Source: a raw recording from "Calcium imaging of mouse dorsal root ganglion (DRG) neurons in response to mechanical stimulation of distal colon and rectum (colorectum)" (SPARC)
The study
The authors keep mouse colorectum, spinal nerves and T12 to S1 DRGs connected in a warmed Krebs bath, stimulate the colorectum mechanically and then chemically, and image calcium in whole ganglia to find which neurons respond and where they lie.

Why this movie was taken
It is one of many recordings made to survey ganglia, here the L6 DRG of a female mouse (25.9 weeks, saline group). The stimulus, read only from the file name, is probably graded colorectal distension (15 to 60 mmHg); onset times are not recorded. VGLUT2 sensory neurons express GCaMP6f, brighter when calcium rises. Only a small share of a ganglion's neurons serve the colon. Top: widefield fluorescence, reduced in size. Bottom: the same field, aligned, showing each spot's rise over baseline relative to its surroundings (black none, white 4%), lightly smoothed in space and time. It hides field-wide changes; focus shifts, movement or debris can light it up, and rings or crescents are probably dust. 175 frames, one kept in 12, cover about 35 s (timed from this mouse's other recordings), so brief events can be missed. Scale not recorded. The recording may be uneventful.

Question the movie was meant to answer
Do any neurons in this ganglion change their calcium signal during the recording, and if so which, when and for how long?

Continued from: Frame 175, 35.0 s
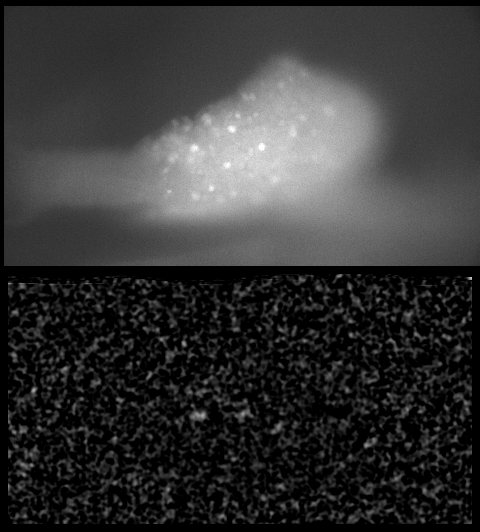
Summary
The L6 ganglion houses sensory somata whose axons link peripheral tissue to the spinal cord. Spikes reaching a soma let in calcium, GCaMP6f brightens, and pumps and buffers restore baseline, so a signal lasting many seconds implies repeated firing. Most neurons showed no convincing response. Two separate cells, about eight soma widths apart, probably fired. The mid-ganglion neuron brightened weakly at 5.2 to 7 s, rose strongly at 10.1 s, held to about 19 s and was nearly at baseline by 22 s; weak events followed at 25.2 to 27.6 s and 29.4 to 31.6 s. The lower neuron rose weakly and intermittently from 19.7 to 23 s, then strongly from 24.1 s, held to 29 s and was lost by 31 s. Both signals outlasted tissue shifts and decayed with the tissue still. The ganglion was displaced four times for about 5 s (4.4 to 9.4, 10.8 to 15.8, 17.4 to 22.4 and 23.8 to 28.9 s). Arcs, nerve or root bands and paired rises switched with these shifts, so they are displacement and focus change. By 35.0 s the ganglion was quiet.

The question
Yes: two neurons probably changed their calcium, the mid-ganglion cell in four events (the main one lasting about 11 s) and the lower cell in two episodes (about 3.5 and 6.5 s). A marginal site (near 2.0, 7.8 and 20.7 s) and one near the tapering end (6.6 s) showed brief transients and are weaker candidates. The bright somata gave no convincing response. No soma is resolved at the two main sites, so adherent debris is not fully excluded, but recurrence and decay in place argue against it. Stimulus times are not recorded. However, the four displacements match the published 15, 30, 45 and 60 mmHg steps of 5 s each (PMC6513768), and the same four-part movement appears in three other recordings of this ganglion. On that inferred timing, the lower neuron joined about 2 s into the third step, responded almost at once to the fourth, and decayed after each ended, so it is probably distension-driven. The mid-ganglion neuron began its main discharge before the second step and fired after the fourth, so distension is not shown to drive it.

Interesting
1. The lower neuron behaves like a high-threshold colonic afferent here, but its threshold may not be fixed. A cell at the same place responds in two other recordings of this ganglion: in one mainly at the last step, in the other strongly from the second step on. Desensitisation between trials or different focal planes could explain this. Confidence is moderate that it is one stretch-sensitive cell, low about the cause. Repeating time-stamped steps at one focal plane, with rest periods varied, would test it.

2. The mid-ganglion neuron's long discharge spans the gap between two steps and ends during the third. It could be a spontaneously active cell, an afferent driven by gut-wall contraction, or one serving another target. Confidence is low. Tracing from the colon, with recordings before any stimulus and after relaxing smooth muscle, would separate these.

3. The ganglion seems to report the stimulus mechanically. It shifts and tilts, the tapering end softening while the blurred end sharpens, probably because the distending colon pulls on its nerves. The first displacement was smallest and the last two similar. Confidence in movement is high, in its cause moderate. Logging colonic pressure with the images would test this and show how far movement limits detection of weak responses.

